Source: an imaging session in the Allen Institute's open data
# Inhibitory neurons in visual cortex keep reporting a still image, then carry a faint negative of it

A mouse that cannot stop guessing runs a useful experiment on itself. In this early training session, every premature lick postponed the next stimulus, so a motionless striped pattern sometimes stayed on the screen for more than a minute. One might expect the inhibitory neurons of primary visual cortex to signal its arrival and then lose interest. They kept reporting it. After 40 seconds their joint activity still told which pattern was present. When the pattern was replaced, they carried a faint inverted copy of their response for many seconds, much like an afterimage.

On top of this steady picture, almost every cell surged with the mouse's guesses, starting before the lick. On average this surge rivalled the response to a real change. Then, 41 minutes in, the mouse stopped working, and the picture stayed as clear as before. All of this comes from one hour in one animal.

## The circuit and the task

Inhibitory neurons release GABA and control when, and how strongly, their excitatory neighbours respond. Other work divides them into families. Parvalbumin cells mainly inhibit cell bodies, somatostatin cells inhibit dendrites, and VIP cells inhibit other inhibitory cells. Further types populate layer 1, just under the surface. Most are only weakly selective for the orientation of a visual pattern (Bugeon et al., 2022, Nature).

Here all the families carried the calcium indicator jGCaMP8s, and they cannot be told apart. Eight planes, from 32 to 312 µm deep, were imaged about 11 times a second in a three-month-old female. They yielded 457 cells, leaving aside those seen in two planes or lying at the drifting margin of the field. Activity is given as ΔF/F, the percentage change in a cell's fluorescence, and ± marks a standard error.

The mouse stood on a wheel facing a stationary grating of light and dark bars. At unpredictable moments the grating turned by a quarter turn, with no blank in between, and a lick within a second earned water. There were 225 such changes among four gratings: 0°, 90°, 180° and 270°.

The mouse had learned to respond but not to wait. While working, it caught 99 of 101 changes, with a median reaction time of 0.31 s. It also spoiled 673 of 800 trials by licking early, and licked on 9 of 20 sham trials in which nothing changed. The tight timing of most hits, 78 of them between 0.22 and 0.45 s, shows that it was seeing the changes as well as guessing. Its impatience kept each grating up for a median of 19 s, and once for 100 s.

## What the cells hold while nothing moves

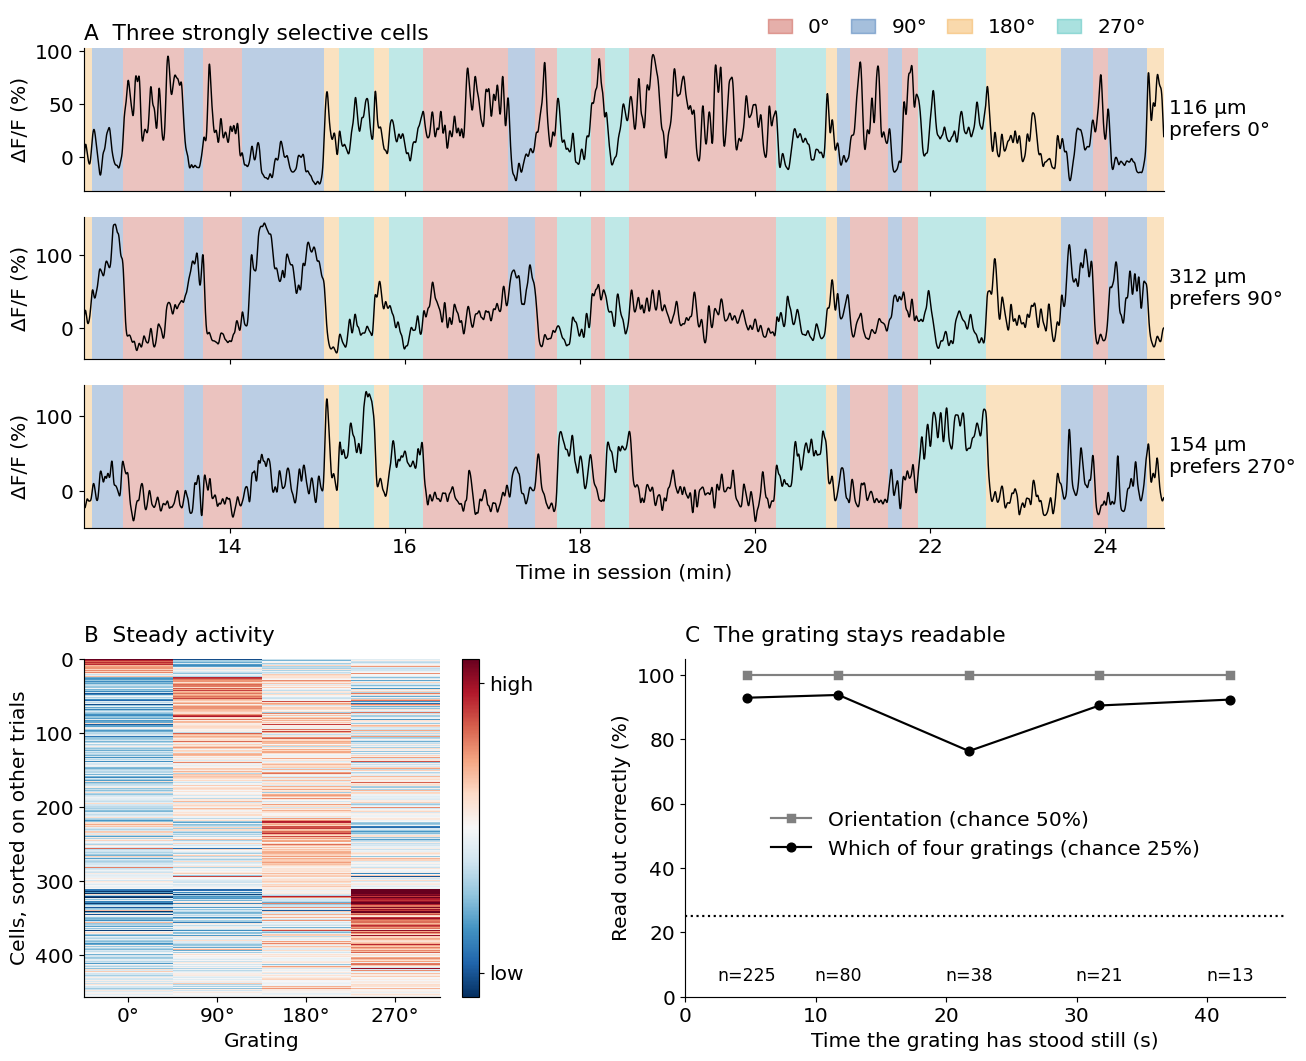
**1. The still grating stays readable for tens of seconds.** Between 3 and 6.5 s after a change, well after the opening burst, 92% of cells had an activity level that depended on which grating was showing. The best cells stepped up and down with the display (panel A), but most leaned only modestly. In the median selective cell, the best and worst gratings differed by 12% ΔF/F, and the grating accounted for about a seventh of the variation between trials.

Together these small preferences were very informative. On held-out trials, the population identified the grating 93% of the time, against a chance level of 25%. Even the 39 cells of the most superficial plane reached 78%. The same pattern of activity identified 29 of 38 gratings after 20 s on the screen, 19 of 21 after 30 s, and 12 of 13 after 40 s (panel C). It never got the orientation wrong, and nearly all its errors confused 0° with 180°.

Licking and wheel movement do not explain this. They identified the grating at chance, whereas the cells reached 96% on trials in which the mouse neither licked nor turned the wheel. Nor is it borrowed light from the neuropil, the mesh of fibres around each cell. The neuropil carried the grating too, but removing its contribution left the cells' accuracy at 95%.

The likely source is continuing visual drive, passed on by nearby excitatory cells. Parvalbumin cells are known to differ from one another in what they respond to, and to be most strongly connected with excitatory cells that respond alike (Znamenskiy et al., 2024, Neuron). Such wiring would give each still image its own lasting pattern of inhibition. Small eye movements may keep the drive fresh, but eye position was not available here.

**2. The cells distinguish gratings that share an orientation.** A stationary grating turned through 180° has the same orientation as before, so a pure orientation detector would treat the two as twins. Yet 83% of cells told at least one pair of twins apart. The population separated 90° from 270° on 99% of trials, and 0° from 180° on 87%. In selective cells, the differences between twins together accounted for about twice as much variation as orientation did.

The preferences were also lopsided (panel B). Of 419 selective cells, only 24 preferred the 0° grating, and 261 were least active during it. Mean activity was 11% ΔF/F under that grating and about 17% under each of the others, including its own twin. This shared dip is only part of the story, since 64% of cells still separated twins when the population's overall level was discounted.

The simplest explanation is that a half turn puts light bars where dark bars were, and that the cells care where the bars fall. The imaged patch is only 400 µm wide and looks at one small part of the screen. Its cells could therefore share a bias for one arrangement of light and dark, while differing in the details. This is an inference, because neither the displayed images nor the cells' receptive fields were available. If it is right, the inhibitory population holds something closer to a local picture than to an abstract orientation.

## What remains when the image goes

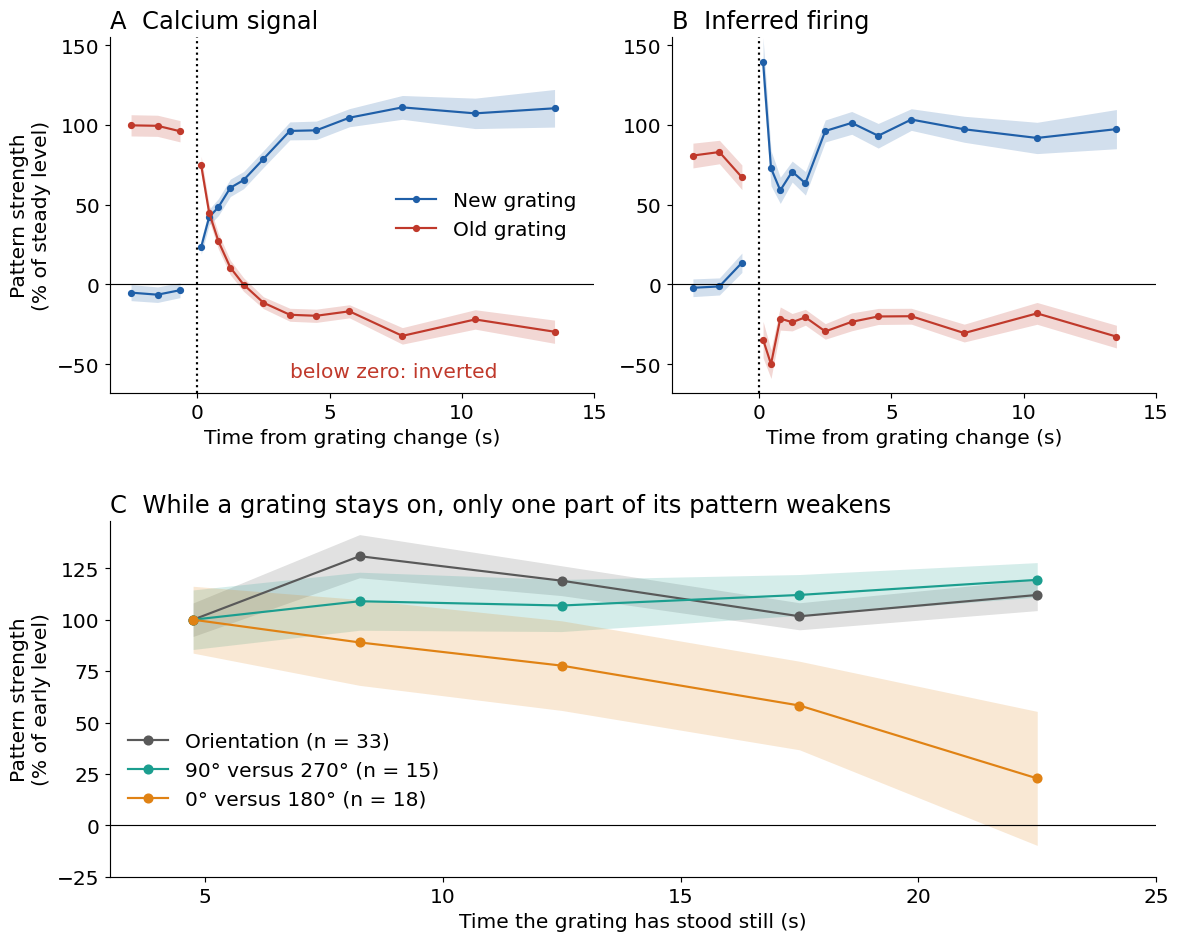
**3. The old grating leaves an inverted trace.** The twins allow a clean test of history. A 90° grating can follow either 0° or 180°, so the present stimulus and the previous orientation are the same, and only the previous twin differs. Panel A follows the activity pattern that separates a grating from its twin, with its usual steady strength set to 100%.

After a change, the old pattern drained from the calcium signal, crossed zero at about 2 s, and kept going. At 3 to 6.5 s it stood at −17 ± 4% (p < 0.001 against shuffled histories). Cells that had favoured the departed grating were now less active than if its twin had been shown. At 7 to 15 s, in the 73 presentations that lasted so long, the trace had not faded (−23 ± 6%).

The first two seconds look like a lingering memory, but they may just be calcium clearing from the cells. In firing inferred from the calcium signal, the pattern flipped within the first second, to −33 ± 6% (panel B), although this holds only if calcium takes about a second or more to clear.

Longer exposure seemed to leave a deeper trace: −24 ± 5% after gratings that had lasted at least 10 s, and −10 ± 6% after briefer ones, a marginally reliable difference. The trace survived allowance for movement and neuropil. The grating still to come, which cannot affect the cells, gave no reliable effect (−5 ± 4%). However, the trace was noisier for the 0° and 180° pair, and not reliable in the 54 motionless trials taken alone (−9 ± 6%).

Slow adaptation is the probable mechanism. Pathways driven by one set of bars lose sensitivity, so the next image arrives with a little of the old one subtracted. Retinal rebound responses are a known source of afterimages, and human experiments suggest that cortex contributes too (Dong et al., 2017, Scientific Reports). This session cannot locate the adaptation, or show that the mouse saw an afterimage.

Adaptation ought also to weaken the pattern while the grating is still on, yet only one part weakened (panel C, with shared fluctuations discounted). After 15 to 25 s, the orientation signal had 107 ± 6% of its early strength, and the difference between 90° and 270° had 116 ± 8%. The difference between 0° and 180° had fallen to 41 ± 25%. That loss was smaller when the mouse stood still, so walking or shifts of gaze may contribute.

## Two bursts, one from acting and one from seeing

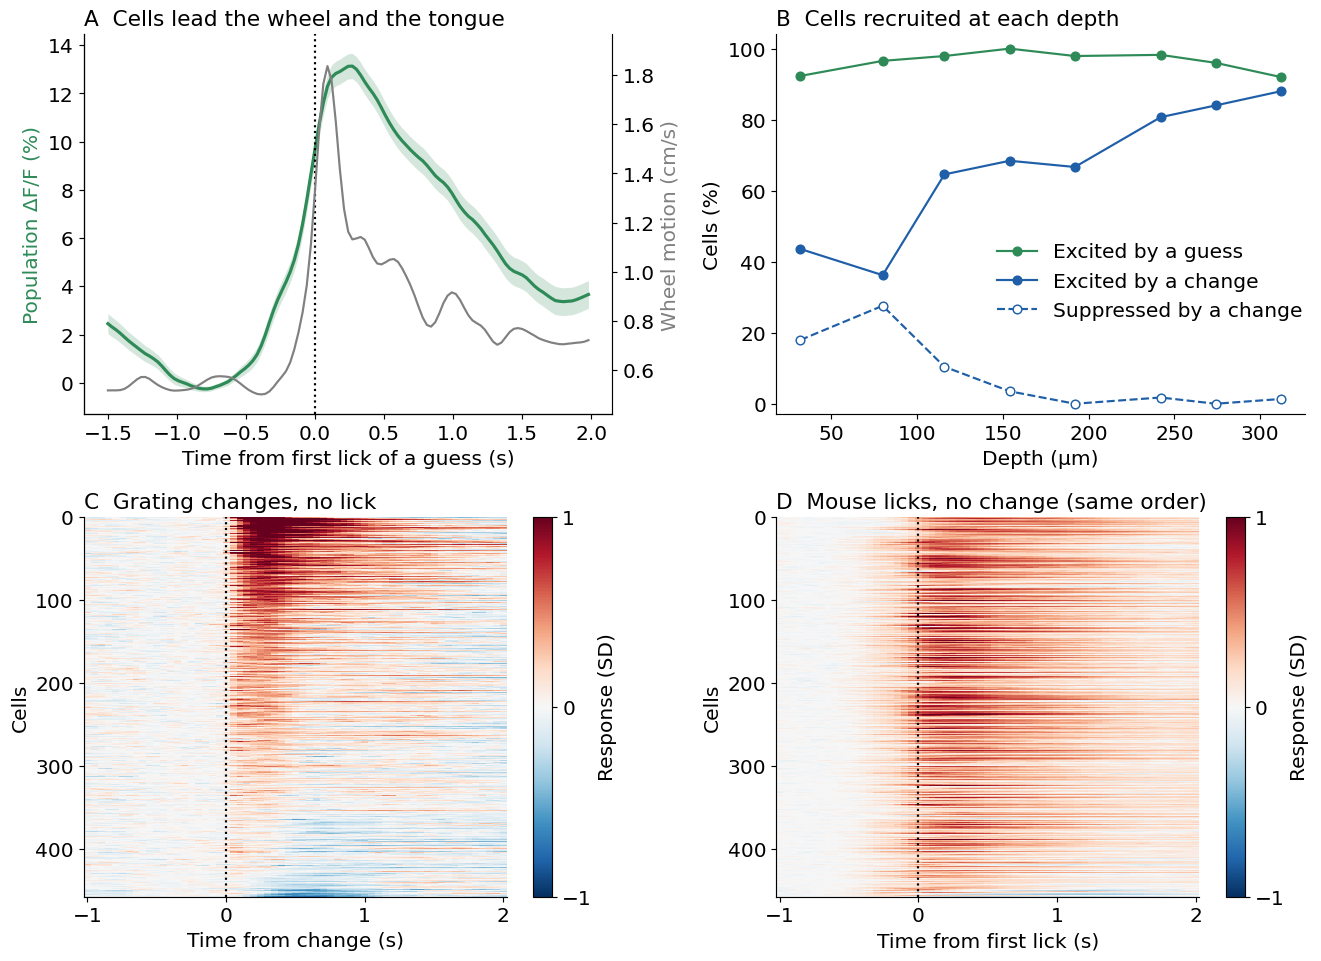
**4. Nearly every cell surges with a guess, starting before the lick.** The mouse made 376 isolated guesses, typically two dry licks at an unchanging screen. These excited 96% of cells and suppressed 2%. The mean rise was 12% ΔF/F, compared with 9% for a real change that the mouse ignored. The population began to climb about 0.4 s before the tongue touched the spout, about a quarter of a second before the wheel stirred, and it peaked just after contact (panel A). By 0.3 to 0.1 s before contact, 82% of cells were already raised. The surge therefore cannot start as a response to touching the spout or finding it dry.

It did not grow with locomotion. It was 13% ΔF/F in the quarter of guesses with the least wheel movement, and 8% in the quarter with the most, when activity was high already. Brain movement is an unlikely cause, because it should brighten some cells and dim others. Subtracting the full neuropil signal still left 87% of cells excited, although the neuropil surged too, and only about a third of cells rose more than it predicted.

The surge was not specific to licking. After the mouse had quit, 20 small twitches of the wheel without any lick produced a surge of 16% ΔF/F, spread over the cells in much the same way (correlation 0.77). It looks like a general signal that the animal is starting to move. Locomotion is known to raise activity in all three major inhibitory families during visual stimulation (Pakan et al., 2016, eLife). Input from motor areas, or a pulse of acetylcholine, could do the same on this shorter time scale. Unrecorded movements of the face or eyes could also come first and drive part of it.

On average, guesses also strengthened the picture. The part of the pattern that signalled orientation grew by 28 ± 5%, and the part that separated twins grew by 17 ± 4%. Either a rise in gain or a small shift of the eyes could do this. Nearly all the long presentations occurred while the mouse was guessing, so its own fidgeting may be one reason the image persisted.

**5. A real change recruits a different mix of cells, weighted towards depth.** Changes that the mouse ignored, nearly all after it had quit, show the visual response without any licking. Across 105 of these, 69% of cells were excited and 7% suppressed. The population rose within one imaging frame, peaked near 0.25 s, and fell to half its peak by about 0.7 s. Sham changes produced nothing.

Depth mattered greatly (panel B). At 32 and 80 µm, roughly layer 1, a change excited 39% of cells and suppressed 24%. At 274 and 312 µm it excited 86% and suppressed 1%. Deep cells are more exposed to neuropil light, but after its full subtraction the excited fractions were still 35% and 75%. Guesses excited 95% of the superficial cells and 94% of the deep ones.

A cell's response to a change said little about its response to a guess (panels C and D). The correlation across cells was 0.27, although each response repeated almost perfectly between separate sets of trials (0.95 and 0.98). It was only 0.38 for the first moments of hits, when the mouse was working. Of the 32 cells suppressed by a change, 27 were excited by a guess. So the circuit does not simply replay its change response when the mouse licks in error.

The depth gradient probably reflects which families live where. In molecularly identified cells, gratings almost always excite the parvalbumin and somatostatin cells that respond. They have mixed effects on VIP cells and on the Lamp5 cells common in layer 1, and they suppress the small Sncg family (Bugeon et al., 2022). Cell bodies do not show where inhibition lands, however. Deeper somatostatin cells send axons up into layer 1, and the neuropil there brightened by 6% after a change, against 9% after a guess.

## Working, drinking and quitting

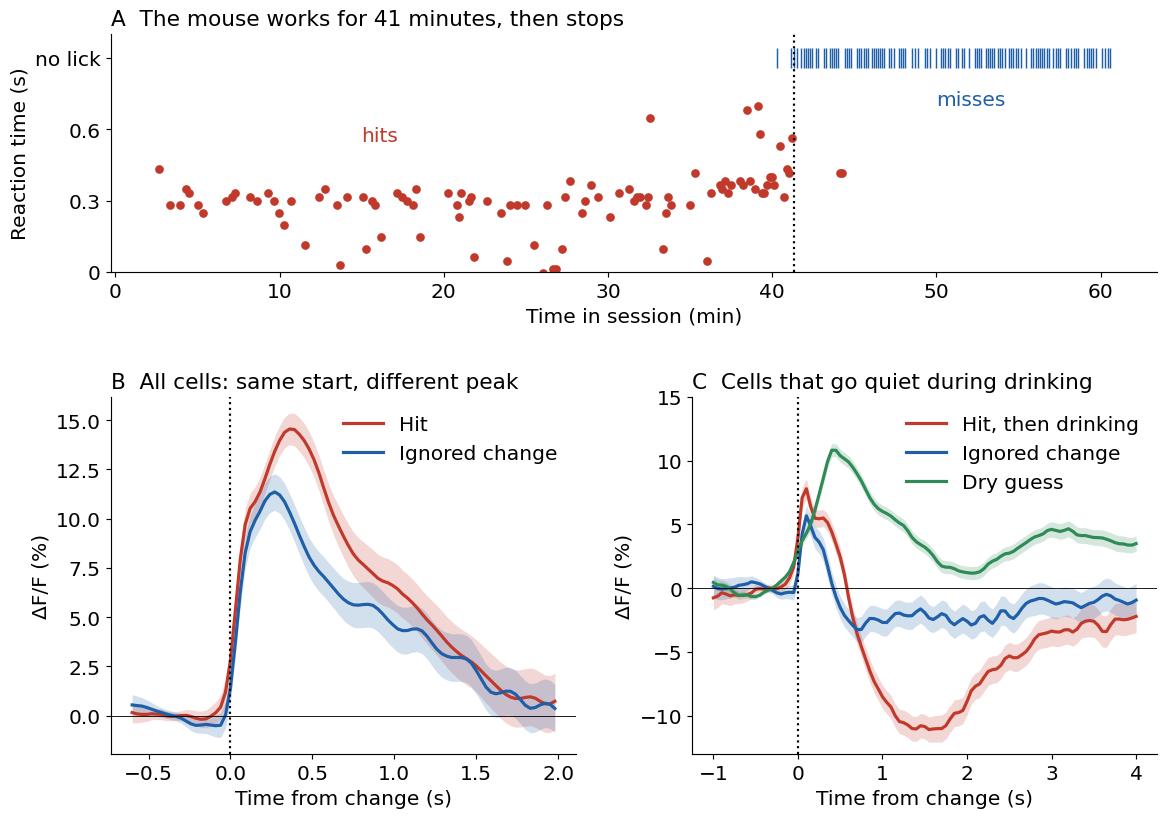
**6. The visual signal outlasts the will to work.** Reactions slowed from about 0.31 s to 0.38 s over the last 20 well-timed hits. Then, having earned about a millilitre of water, the mouse stopped (panel A). It answered only 2 of the next 109 changes, and left each of ten free drops unlicked for at least 20 s. Satiety is the obvious guess.

The inhibitory cells went on seeing. In the first 0.15 s, their response was 9.3 ± 0.7% ΔF/F on hits and 8.0 ± 0.8% on ignored changes, with no reliable difference (panel B). Much the same cells responded in both states (correlation 0.89). The steady pattern from the working period identified 93% of the gratings shown after the mouse had quit.

Hits pulled ahead only around the time of the lick, rising by 13% against 9% at 0.3 to 0.6 s. The extra activity fell on the cells that guesses also favoured (correlation 0.51), so part of it is probably the action surge. Even this gap is uncertain. Hits started from a lower baseline and reached the same absolute level, about 25% ΔF/F, and the difference was marginal between the last 30 hits and the first 30 ignored changes (p = 0.07). The failure to respond therefore seems to arise beyond this circuit's registering of the stimulus.

Several cells did appear to fall silent as the mouse quit. But 19 of the 20 that lost over a third of their brightness lay at the excluded margin, and were almost certainly drifting out of view.

**7. A quarter of the cells go quiet during drinking.** Between 1.2 and 2.2 s after a rewarded change, the mouse was lapping at 6.5 licks a second, yet the population average was nearly back at baseline. That average hid a split. A third of the cells remained raised, most of them visually driven cells, while 26% had dropped below their starting level. Only 7% dropped after an ignored change.

On held-out trials, the most clearly suppressed cells fell by 10 ± 1% ΔF/F, reaching a trough at about 1.5 s (panel C). The same cells fell by only 2% after ignored changes. They stayed 2% above baseline after dry guesses, which the figure aligns to the usual moment of the lick. The dip was at least as deep when the wheel had been still beforehand, so it is not the end of a run.

The suppressed cells occurred at every depth. Only 40% of them were excited by a change, compared with 79% of other cells, but 93% were excited by a guess. Their activity thus rises as licking starts and falls during rewarded licking. They evidently do not count tongue movements.

Reward is known to excite most VIP cells across the cortex (Szadai et al., 2022, eLife), and those cells could in turn inhibit this group. In whisker cortex, parvalbumin cells fire less on hits than on misses after an unchanged first response, although on a much faster time scale (Sachidhanandam et al., 2016, Cell Reports). Alternatively, these cells may simply lose their drive when a restless mouse settles down to drink. Water, sustained licking, posture and having just detected a change cannot be separated here.

## What the circuit appears to do

In this mouse, the same inhibitory population carried signals on three time scales. Bursts lasting about a second marked a new image or a new action. A largely steady pattern lasting tens of seconds described what was on the screen. A weaker, inverted pattern reflected what had been there before. The average of all the cells shows the bursts well but says little about the other two, which lie mostly in the differences between cells.

A reasonable guess is that steady, image-specific inhibition offsets the excitation from a scene that is not changing, so that a departure from it stands out. Testing that would require recording the excitatory cells and the eyes as well. What this session shows is that such a pattern of inhibitory activity exists early in training, and that it is present whether or not the animal is working.

